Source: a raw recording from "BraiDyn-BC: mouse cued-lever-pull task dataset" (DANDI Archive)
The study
An open collection made to relate cortex-wide activity to movement and to behavioural change. Head-fixed mice learned over 15 sessions to pull a lever after a tone for water; they were also imaged at rest and, after training, under anaesthesia with sensory stimulation.

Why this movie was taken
It is one of many resting-state recordings, not chosen for its content and possibly uneventful. Awake, satiated male VG1-GC#48 (VGluT1-Cre::Ai162, 184 days), after training day 7; no tones or rewards, lever free to pull. GCaMP6s in excitatory neurons reports population calcium through the intact skull, not single cells. Olfactory bulbs are at top, visual cortex at bottom, left hemisphere on the left. Left panel: blue-excited fluorescence, fixed contrast. Right: blue minus violet dF/F, brighter = more active, relative to each pixel's 25th percentile in this clip, -5.8% (black) to +25.2% (white); some blood-flow signal remains on vessels. Excerpt of 59.4 s, 199 frames, about 0.3 s apart, each averaging 9 raw frames, so faster changes are blurred. Lever pulls: 8.4, 36.5-37.2, 42.8-43.5, 48.3-49.0, 49.5 s; licks: 36.5-36.7, 42.9-43.1, 48.4-48.9 s. Load-sensor movement (2 s means, session average 1) was 3.0-4.8 over 22-30 s, 3.1 at 36-38 s and 3.7 at 48-50 s. Spatial scale not recorded.

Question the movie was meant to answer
How does activity across the dorsal cortex vary at rest, and does it relate to spontaneous movement, lever pulls or licks?

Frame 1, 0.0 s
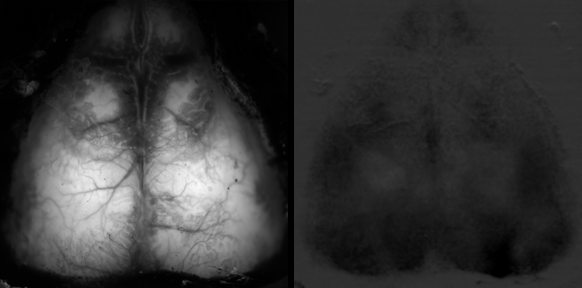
The dorsal cortex of an awake, satiated mouse is in a low-activity state as the clip opens. Across both hemispheres, its excitatory neurons carry GCaMP6s, which brightens when spiking lets calcium in. Each pixel pools many cell bodies, dendrites and axons, weighted toward superficial layers. Frontal motor areas lie behind the olfactory bulbs, somatosensory cortex spreads to the sides, retrosplenial cortex flanks the midline, and visual cortex lies at the back. The left panel shows this tissue under branching surface vessels, whose haemoglobin absorbs the light; its uneven brightness reflects expression and optics as well as calcium, so activity is better read from dF/F.

Long-range and callosal connections normally make these areas fluctuate together, often symmetrically. In other mouse studies, movement and arousal account for much of this variation, so the test here is whether activity follows spontaneous movements, pulls and licks without cues or reward.

At this moment most of the cortex sits near or below its own 25th percentile. Posterior visual cortex is lowest, most strongly in a patch on the right, while the central somatosensory–parietal region is slightly higher, particularly on the left. That probably reflects a quiet interval between activations, although residual blood-volume signal could contribute to the darkest patch.

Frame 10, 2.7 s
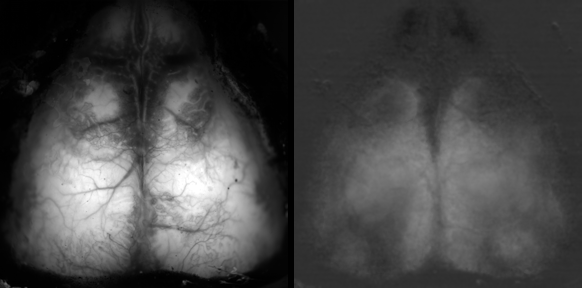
The resting cortex is passing activity between networks within about two seconds, rather than rising and falling as one sheet. Excitatory neurons in right posterior visual cortex activate first, at 0.3-0.6 s, with only a weak left counterpart that strengthens as the right fades. Anterolateral frontal motor areas then activate in both hemispheres, from 0.9 s and clearest at 1.2-1.8 s, and the activity extends back along the lateral sensory margin while visual cortex falls well below baseline. By 2.4 s the pattern is reversing: retrosplenial and visual populations recover, and at 2.7 s moderate activity covers retrosplenial, parietal and somatosensory cortex as the frontal areas fade.

The bilateral symmetry of the frontal phase fits shared callosal or thalamic drive. The initial dark visual patch reversed within 0.3 s, so it was more likely a trough in neuronal activity than slow blood-volume change. No pull or lick is logged here, so neither is needed for this sequence; unlogged whisking or facial movement could still contribute.

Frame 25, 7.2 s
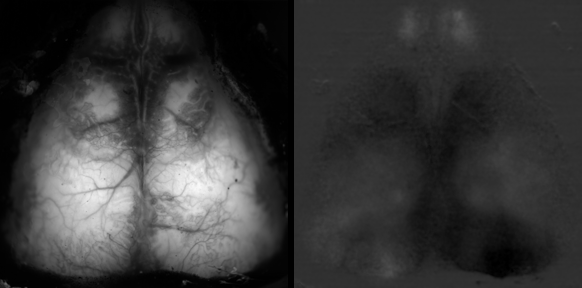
The cortex passes through two waves of sensory and visual activation, separated by a deep visual trough, then falls quiet. Parietal, somatosensory and posterolateral populations are broadly active in both hemispheres at 3.0 s and narrow by 3.6 s to matching foci in the medial parietal or hindlimb/trunk somatosensory region, probably reflecting shared callosal or thalamic drive. Both visual cortices then surge together at 3.9 s, by 11-12%, before dropping deeply at 4.8-5.1 s while frontal motor areas are modestly active, repeating the earlier opposition. That opposition is not fixed: sensory and parietal populations rise from 5.4 s, visual cortex joins at 5.7 s and lateral frontal areas at 6.3 s.

The second visual response is much stronger on the left, about 24% against 6% at 6.0 s, so lateralised input or local recurrent excitation probably adds to any global arousal signal. Both olfactory bulbs brighten too, perhaps with sniffing, which was not recorded here. By 7.2 s firing has probably dropped sharply: right visual cortex is below baseline, with only weak activity left in left posterolateral cortex, right somatosensory cortex and the bulbs. No pull or lick accompanies these waves, and load-sensor movement stays below its session average.

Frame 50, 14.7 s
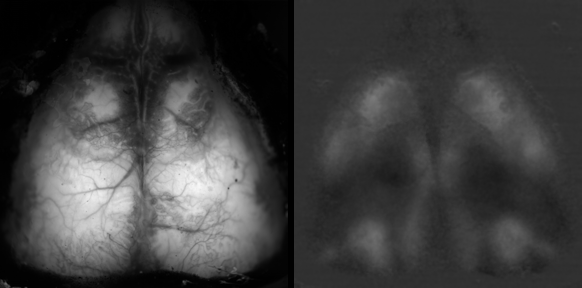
The frontal motor areas produce their strongest activation so far at 8.4 s, in the frame of the first lever pull, after a trough across nearly all of the cortex at 7.8 s. The activation is nearly symmetric, about 15% on each side, extends back along the lateral sensory margin, and is largely gone by 9.6 s. Excitatory neurons there may be contributing to the pull or to accompanying body or facial movement. Blurred timing and slow GCaMP6s cannot show which came first. A frontal activation almost as strong, 13-14%, comes at 12.6 s with no logged pull and little load-sensor movement, so this pattern is not specific to pulling.

At 10.8 s right visual cortex surges while the left responds weakly, reversing the earlier side bias, so the two sides can be recruited unequally. Both then fall deeply by 12.0-12.3 s. Uncorrected blood volume could deepen this trough, but the weakly activated left side falls too, suggesting a shared drop in neuronal drive.

Medial frontal and retrosplenial populations activate together at 13.5-13.8 s. By 14.7 s paired visual foci, midline retrosplenial bands and frontal-lateral areas are active together, while central somatosensory-parietal cortex stays low: visual and frontal networks are not obligate opponents.

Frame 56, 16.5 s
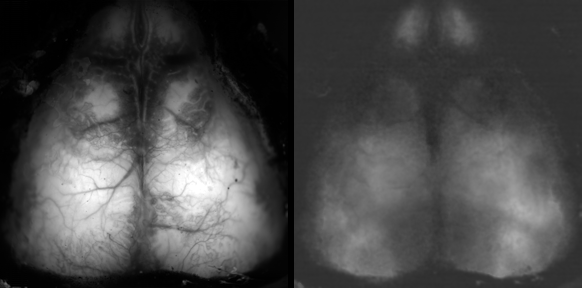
The cortex switches within about 0.6 s from a frontal-retrosplenial pattern to a sensory one. Both frontal motor areas and their lateral extensions strengthen to a symmetric peak at 15.6 s; the midline retrosplenial bands peak slightly earlier, at 15.3 s, and the paired visual foci persist, the right one strongest at 15.0 s. Central somatosensory-parietal cortex stays low throughout. At 15.9 s the frontal, retrosplenial and left visual populations fade as a right posterolateral focus, probably near auditory or lateral visual cortex, appears. By 16.2 s somatosensory, parietal and visual populations are active in both hemispheres, and at 16.5 s they strengthen while frontal cortex goes quiet.

The right-sided start suggests a local input that quickly recruits both hemispheres, although shared thalamic or arousal drive could do the same. Both olfactory bulbs also activate, as in the earlier surge, so sniffing, perhaps with whisking, is a plausible but unrecorded trigger. This switch is too fast to be mainly blood volume. The frontal peak again comes without a logged pull or lick, further weakening any pull-specific reading.

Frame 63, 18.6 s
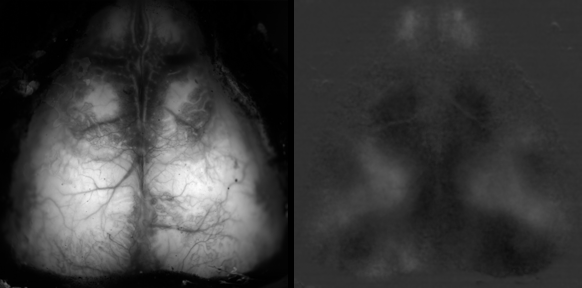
The sensory activation peaks and collapses in about a second, and the frontal network takes over briefly. Right lateral somatosensory and posterolateral populations are strongest at about 16.8 s, while left visual cortex peaks at 17.1 s. The right-sided lead therefore does not persist, which favours overlapping inputs over one symmetric arousal signal. Frontal motor areas sit below baseline meanwhile, and by 17.4 s central activity has narrowed to paired parietal-somatosensory foci.

By 18.0 s visual cortex has dropped sharply and both frontal motor areas are active again. They too fall below baseline by 18.6 s, along with retrosplenial and visual cortex (deeper on the right), leaving weak parietal-somatosensory bands. Firing has probably fallen steeply, since GCaMP6s itself decays slowly; a delayed blood-volume rise could deepen this trough. The olfactory bulbs fade more gradually, so they are only loosely tied to the cortical surge. Again, no pull or lick is logged, but load-sensor movement averages 1.3 over 16-18 s, the highest so far, so a slight body movement may have helped drive the surge.

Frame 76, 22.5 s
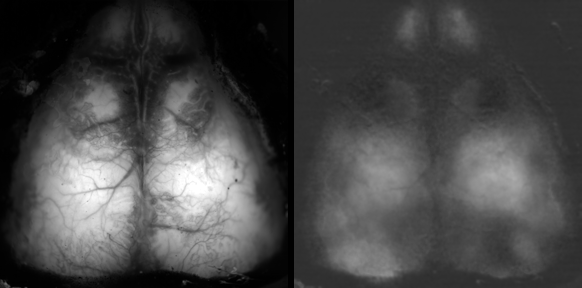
The cortex goes from alternating regional activations to one broad, bilateral activation around the start of a bout of body movement. Before it, the frontal motor areas and their lateral extensions fall deeply at 19.2 s. From 19.5 s excitatory neurons in visual cortex surge, far more on the right (18% at 19.8 s), together with retrosplenial and medial frontal bands. The visual areas then fall deeply one after the other while the frontal areas are active: the left is lowest at 20.4 s and the right at 20.7 s. Delayed blood volume could deepen the right trough after its strong surge, but the left falls as far after a weak one, suggesting a drop in drive too.

After a quiet frame at 21.3 s, medial frontal and retrosplenial populations activate first, on both sides of the midline at 21.6 s, and nearly all the dorsal cortex follows almost symmetrically at 21.9 s. This fits shared arousal or movement-related drive entering through the medial network. By 22.5 s activity concentrates in both somatosensory-parietal regions, with left visual cortex and the bulbs, while lateral frontal areas fade. Load-sensor movement averages 0.7 over 20-22 s and 3.0 over 22-24 s, so limb and trunk feedback probably contributes later, but 2 s averages cannot show whether cortex or movement led. No pull or lick is logged.

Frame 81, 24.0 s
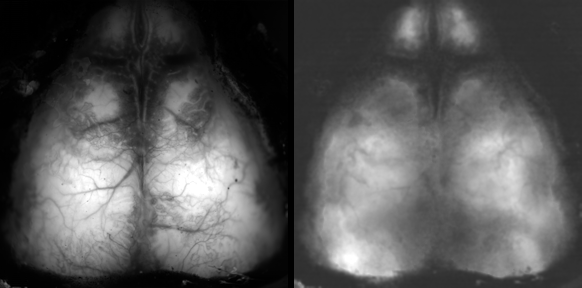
The cortex now sustains its activation instead of collapsing within about a second, as earlier surges did. Both somatosensory–parietal regions stay active throughout and strengthen after 23.1 s, which fits continuing limb and trunk feedback plus arousal during this movement bout. GCaMP6s decays slowly, so repeated firing would also summate into such a climb.

Other networks still alternate on top of this. Frontal motor areas and their lateral extensions reactivate at 22.8–23.1 s while left visual cortex weakens, then fade at 23.4 s. Left visual and posterolateral populations then rise, and by 24.0 s most lateral cortex is active, with the strongest focus in left posterolateral visual cortex. The right counterpart is weaker, so a global signal alone does not explain it. Retrosplenial and medial visual cortex stay comparatively low, so the recruitment is selective.

The olfactory bulbs brighten too, perhaps with sniffing. Vessels now stand out darkly over somatosensory cortex, so blood flow probably alters the signal there. No pull or lick is logged.

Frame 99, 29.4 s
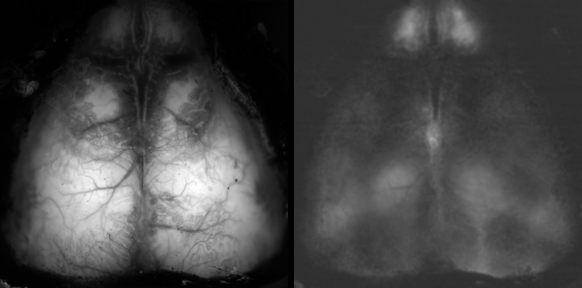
The cortex holds its broadest activation of the movement bout for about two seconds, withdraws from frontal areas, activates posteriorly once more and then shuts down. From 24.9 to 26.4 s excitatory neurons in frontal motor, somatosensory and lateral visual cortex are active in both hemispheres, strongest in lateral somatosensory cortex at 25.2 s, while retrosplenial and medial visual cortex stay low. The level dips at 25.5-25.8 s, mostly in central somatosensory cortex, and recovers fully by 26.4 s. Frontal and lateral areas then fade, and by 27.0 s mean cortical signal has halved.

A second wave at 27.6-28.2 s raises parietal, posterolateral and visual populations to about 20% on both sides, with medial frontal areas but little lateral frontal activity. The same movement bout can thus engage different networks in succession, perhaps as the movement or arousal changes. By 29.4 s only weak parietal-posterolateral activity remains. Load-sensor movement averages 4.4 over 28-30 s, but movement may have stopped within that bin, so the final decline could follow its end, with adaptation or delayed blood volume as alternatives.

The olfactory bulbs peak at 26.7 s and again with the posterior wave, at 27.6-28.2 s, perhaps with sniffing. The sharp midline focus lies along the sinus and is probably partly vascular. No pull or lick is logged.

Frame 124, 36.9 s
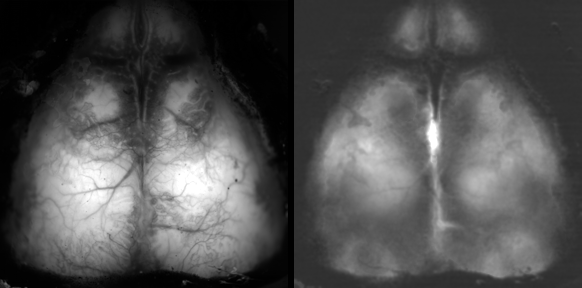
The cortex returns to alternating regional activations after the movement bout, then a visual surge gives way to a pull-related pattern within about 0.6 s. Lateral somatosensory cortex is slightly below baseline at 30.6 s. The frontal motor areas activate symmetrically at 31.8-32.1 s while visual cortex is low. By 33.0 s this has reversed, with strong parietal-somatosensory and visual activity and bright bulbs; load-sensor movement averages 1.9 over 32-34 s, so body movement may contribute. Visual cortex then stays active on both sides until 35.7 s, around 10%, although movement averages only 0.2 over 34-36 s, so this sustained visual activity does not need body movement.

At 36.0 s both visual cortices surge, to 25% on the right and 16% on the left, with medial frontal and retrosplenial populations, about half a second before the logged pull. Arousal, a visual input or the start of movement could cause this; it fades by 36.3 s. From 36.6 s, with the pull and licks, lateral frontal, lateral and central somatosensory populations take over on both sides while medial cortex stays lower. Motor output, orofacial and limb feedback and arousal probably combine, as in the earlier bout. The bright midline follows the sinus and a side vein, strengthening the vascular or movement-artefact reading there.

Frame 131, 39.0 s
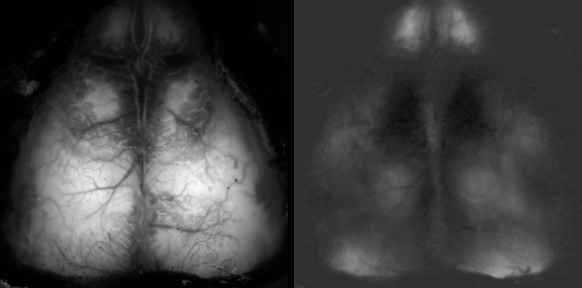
The cortex's pull-related activation peaks as the pull ends, then shuts down from front to back. Excitatory neurons in both somatosensory-parietal regions strengthen through 37.2-37.5 s, most in a right parietal focus, while the lateral frontal areas begin to fade. Limb and trunk feedback probably contributes to this late peak, as load-sensor movement averages 3.1 over 36-38 s, though slow GCaMP6s summation also delays it.

By 38.7-39.0 s the medial frontal areas fall symmetrically below baseline and paired parietal foci linger weakly, resembling the earlier bout's ending but faster. Shared loss of drive or inhibition could explain the frontal trough. Delayed blood volume may deepen it, but these areas were only modestly active beforehand.

Far-posterior visual cortex stands out on both sides by 39.0 s. The olfactory bulbs peak at 38.1-38.4 s, more than half a second after the cortex, and are still bright at 39.0 s, so they follow the cortical surge late rather than sharing its decline. The midline sinus signal collapses by 37.5 s while neighbouring cortex is still strong, supporting a vascular or movement origin.

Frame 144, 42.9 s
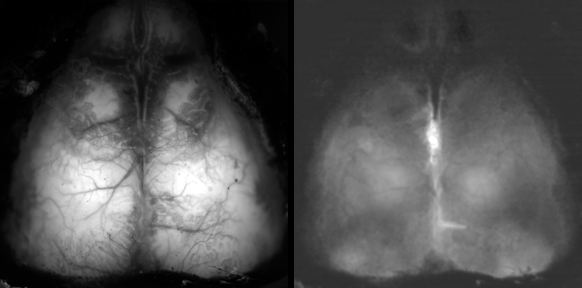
The cortex completes its post-movement shutdown, resets its regional networks, then activates broadly with another pull and licking. Frontal and lateral populations are deeply low at 39.6 s. By 40.2 s the trough covers sensory and visual cortex while frontal areas recover. Shared withdrawal of drive is likely, perhaps deepened by blood volume, but the return of paired visual foci alongside frontal motor areas by 40.8 s is too quick for blood volume alone.

Activity moves to retrosplenial and medial cortex by 41.7 s, then to both central motor–somatosensory regions at 42.3 s, before the pull logged at 42.8 s. This could reflect preparation or unlogged limb movement. At 42.9 s, with pull and licks, most cortex is active, strongest in paired parietal–somatosensory foci, so sensory feedback probably adds.

The olfactory bulbs are below baseline just beforehand, so a bulb surge is not required. The sinus and same side vein brighten again, strengthening a movement-linked vascular or artefact reading.

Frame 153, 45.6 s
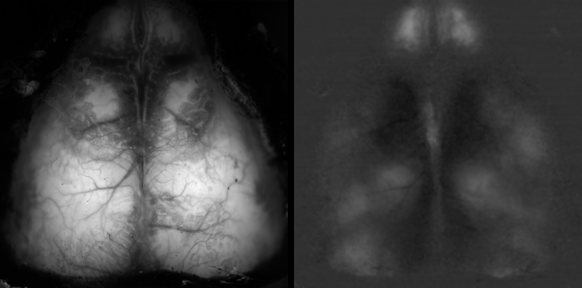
The cortex's pull-related activation peaks around the end of the pull, then withdraws over about two seconds, from medial areas first. By 43.8 s excitatory neurons in lateral frontal, somatosensory, parietal and visual cortex are active in both hemispheres, strongest in paired parietal-somatosensory foci, fitting forelimb and orofacial feedback plus slow GCaMP6s summation. Load-sensor movement averages 1.9 over 42-44 s, above its session mean but below the earlier bout and pull, so such broad recruitment does not need the most vigorous movement; arousal could add to it.

Medial frontal and retrosplenial cortex dim by 44.4-44.7 s while the parietal foci and lateral frontal-sensory margins persist. By 45.6 s the medial areas are below baseline, with weak parietal, right lateral somatosensory and left visual activity remaining. This third similar ending suggests a repeatable loss of drive, perhaps deepened by blood volume.

The olfactory bulbs rise from 43.2 s and stay bright as cortex fades, again suggesting separate drive, possibly sniffing. The sinus and side vein collapse by 43.8 s, while cortex is at its peak, so their signal is not simply neuronal.

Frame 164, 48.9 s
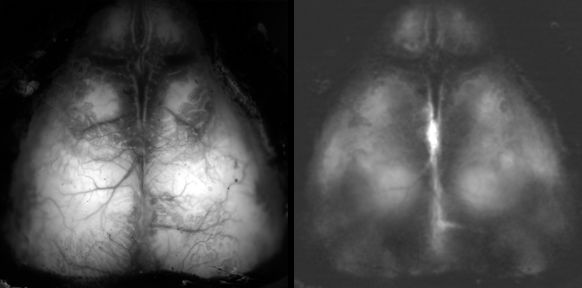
The cortex finishes its shutdown, recovers first in visual areas, then switches to a movement-related pattern with the next pull and licks. At 46.2 s nearly all of it is below baseline, deepest in visual cortex on both sides. Left visual populations recover by 46.8 s and the right by 47.4 s, while somatosensory cortex stays low. The quick visual rebound argues for renewed neuronal drive rather than blood volume alone.

Weak bilateral frontal activity at 47.7 s, then lateral somatosensory and parietal activity at 48.0 s as the visual foci weaken, precede the pull logged at 48.3 s. They could be preparatory or follow unlogged movement, but similar activity has appeared without pulls. By 48.3 s the visual foci have collapsed as frontal and lateral sensory areas activate, and paired parietal-somatosensory foci strengthen by 48.9 s. Motor output, limb and orofacial feedback and arousal probably combine, as load-sensor movement averages 3.7 over 48-50 s. Visual cortex stays comparatively low, unlike during the previous pull, so its recruitment is not a fixed part of this pattern.

The olfactory bulbs again rise from below baseline, and the sinus and side vein brighten with movement onset.

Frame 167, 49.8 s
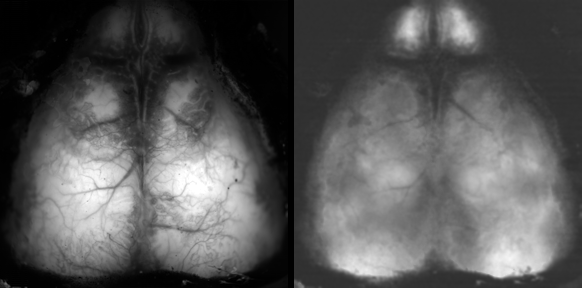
The cortex adds visual cortex to the movement pattern as the pull and licks end and a second, brief pull follows. Excitatory neurons in the paired parietal-somatosensory foci and lateral sensory margins keep rising to 49.5 s, fitting limb and orofacial feedback plus GCaMP6s summation. In that frame, which contains the second pull, medial frontal, retrosplenial and visual populations rise too, visual cortex most abruptly, from about 1% to 13% within 0.3 s, so nearly all dorsal cortex is active. By 49.8 s far-posterior visual cortex is strongest on both sides, more extensively on the right, while somatosensory cortex begins to weaken.

Earlier pull-related activations ended with medial areas falling, so this ending is not fixed. Arousal during continuing movement could drive the late visual recruitment, as could a visual input; neither was measured here.

The olfactory bulbs brighten steeply, again perhaps with sniffing. The sinus signal collapses by 49.2 s and does not return with the second pull, which has no licks, so it is not tied simply to pulling; licking-related movement or straining is possible.

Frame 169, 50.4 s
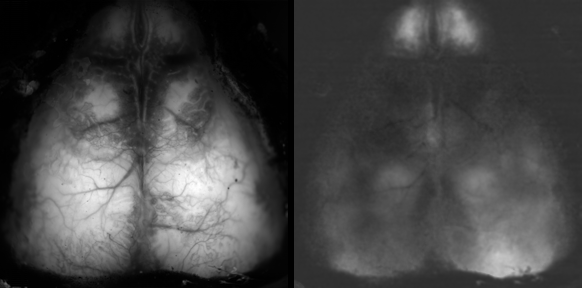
The cortex now shuts down from front to back within about 0.6 s of the broad activation, so the late visual phase delayed the usual post-pull ending rather than replacing it. Frontal motor and lateral sensory populations fade first, faster on the left, and by 50.4 s frontal cortex is near or below baseline while the paired parietal-somatosensory foci linger weakly. Firing has probably dropped sharply across both hemispheres, and incompletely corrected blood volume could steepen the fall.

Visual cortex splits by side: the left is already fading at 50.1 s while the right holds its peak, and the right remains the most active cortex at 50.4 s. Shared arousal cannot alone explain that; lateralised input or local recurrent excitation probably adds to it.

A small anterior midline patch also outlasts its surroundings, so medial areas do not lead this shutdown as they did after the 42.8 s pull; the patch may be partly vascular. The olfactory bulbs fall by about a third while mean cortical signal falls by nearly two-thirds, again outlasting cortex.

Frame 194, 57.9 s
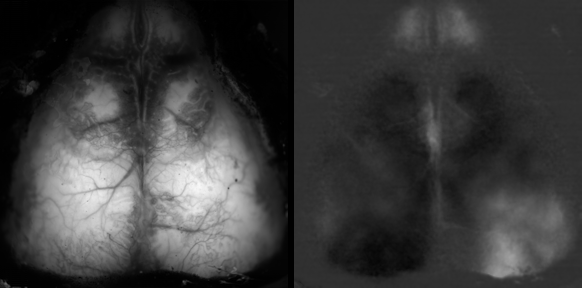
The cortex returns to alternating regional activations with no logged pull or lick, including the strongest frontal activation of the clip so far. Right visual cortex stays active until 51.3 s after the rest has quietened, and at 51.6 s lateral somatosensory cortex is low on both sides. Frontal motor areas then activate symmetrically at 52.2-52.5 s and fade by 52.8 s, right visual cortex surges alone at 53.4 s, and medial frontal populations lead a brief broad rise at 54.0-54.3 s. After another frontal activation at 54.9 s and a quiet frame at 55.5 s, both frontal areas jump within 0.3 s to about 16% at 55.8 s, with retrosplenial and lateral cortex, and somatosensory-parietal activity follows at 56.1-56.4 s. Load-sensor movement averages 0.3 over 54-56 s, so this network requires neither a logged pull nor vigorous movement; whisking or facial movement remains possible.

Frontal areas activate again at 56.7-57.0 s. By 57.9 s they are below baseline and right visual-posterolateral cortex is strong, while left visual cortex is deeply low. The left was already low at 57.0 s without a preceding surge, so a delayed blood-volume response to its own activity explains this poorly; lateralised input or local recurrence is more likely.

The olfactory bulbs brighten at 54.6-54.9 s and again at 56.4 s, after the broad cortical rises. The anterior midline patch persists through these changes, supporting a partly vascular origin.

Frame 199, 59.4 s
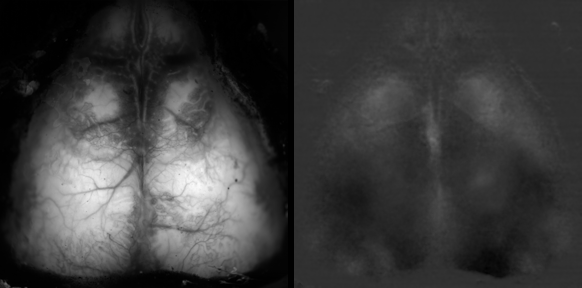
The cortex ends the clip still passing activity between networks, with no logged pull or lick. Excitatory neurons in medial frontal cortex recover on both sides by 58.2 s, as a small focus appears in left lateral visual cortex beside a still-low medial part. The right visual–posterolateral surge then fades, so the side difference largely dissolves within a second; callosal recruitment or a separate left input could explain the left focus.

By 58.8 s medial frontal and retrosplenial cortex are active together, fitting their known reciprocal connections. They weaken by 59.1 s, and at 59.4 s the anterolateral frontal motor areas activate symmetrically with their lateral extensions, while posterolateral cortex and right medial visual cortex are low. Medial and lateral frontal populations therefore act as partly separate networks.

The olfactory bulbs fade by 59.1 s, before this frontal rise. Across the clip, movement and pulls accompany broad activation, but regional alternation continues without either, so logged behaviour explains only part of the resting activity.

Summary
Excitatory neurons in the dorsal cortex form coupled regional networks. GCaMP6s reports their pooled calcium, and shared callosal, thalamic or arousal drive probably keeps the hemispheres largely matched. From a quiet start, activity alternated between frontal motor areas with their lateral extensions, parietal-somatosensory cortex, retrosplenial with medial frontal cortex, and visual cortex, often within a second. At 15.6-16.5 s, for example, a symmetric frontal pattern gave way to a sensory one. Visual cortex sometimes favoured one side: left at 5.7-6.6 s, right at 10.8 and 57.9 s.

Around the start of strong body movement, midline areas rose first (21.6 s), then nearly all cortex (21.9 s). Activation stayed broad until 26.4 s, with a second, posterior wave at 27.6-28.2 s, and was nearly gone by 29.4 s. Pulls with licks at about 36.9, 42.9 and 48.9 s brought shorter activations of frontal, lateral and parietal-somatosensory cortex, probably combining motor output, sensory feedback and arousal; each ended within about two seconds. Alternation then resumed, including the clip's strongest frontal activation (55.8 s).

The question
The movie answers this in part. Resting activity varies as fast alternation between regional networks, mostly bilateral but with lateralised visual surges. Its overall level follows body movement closely: averaged over 2 s, mean cortical signal correlates with the load sensor at 0.88 (0.81 without the long bout; no more than 0.41 when the two are shifted against each other). This mouse's two task recordings (0.81 and 0.79) and another resting mouse (0.65) agree; a resting mouse whose movement hardly varied does not (0.13). All three pulls with licks recruited similar populations.

Which network is active is less tied to logged behaviour. Strong frontal activity came with a pull (8.4 s) but also without pulls and with little load-sensor movement (12.6, 55.8 s), and visual cortex stayed active at 34-36 s while movement was low. A visual and medial surge at 36.0 s preceded the 36.5 s pull, but one event cannot show preparation. Pulls, licks and movement overlap, and blur, slow GCaMP6s and 2 s movement averages hide most leads and lags. Causes cannot be separated.

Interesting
1. Visual cortex can surge in one hemisphere while the other is weak or low (6.0, 10.8, 53.4, 57.9 s). The two visual areas correlate at 0.74, other paired areas at 0.94-0.99; weaker bilateral coupling of monocular visual cortex is known from other mice [PMC6510533]. Lateralised input or local recurrence could explain it. I am confident of the asymmetry but unsure of its cause. Eye tracking, recording in darkness and silencing one side would test it.

2. The olfactory bulbs follow broad cortical activation about 0.6 s late (correlation 0.78) and outlast it at several endings (39.0, 45.6, 50.4 s). Sniffing could drive them separately, or their calcium signal could simply decay more slowly. I am fairly confident of the lag; sniffing is a guess. Recording respiration, then blocking a nostril, would test it.

3. The midline sinus and a side vein brighten with all three licking pulls (36.9, 42.9, 48.9 s), in the uncorrected fluorescence too, and collapse while cortex stays active. In a later session of this mouse the sinus signal came with licks that had no pull, so licking or straining is a better candidate than pulling, through venous pressure or skull movement. A non-neuronal contribution is likely, though midline signal also rises without licks during body movement (27.6-28.2 s). GFP-only mice, the violet channel alone and intracranial pressure recording would test it.

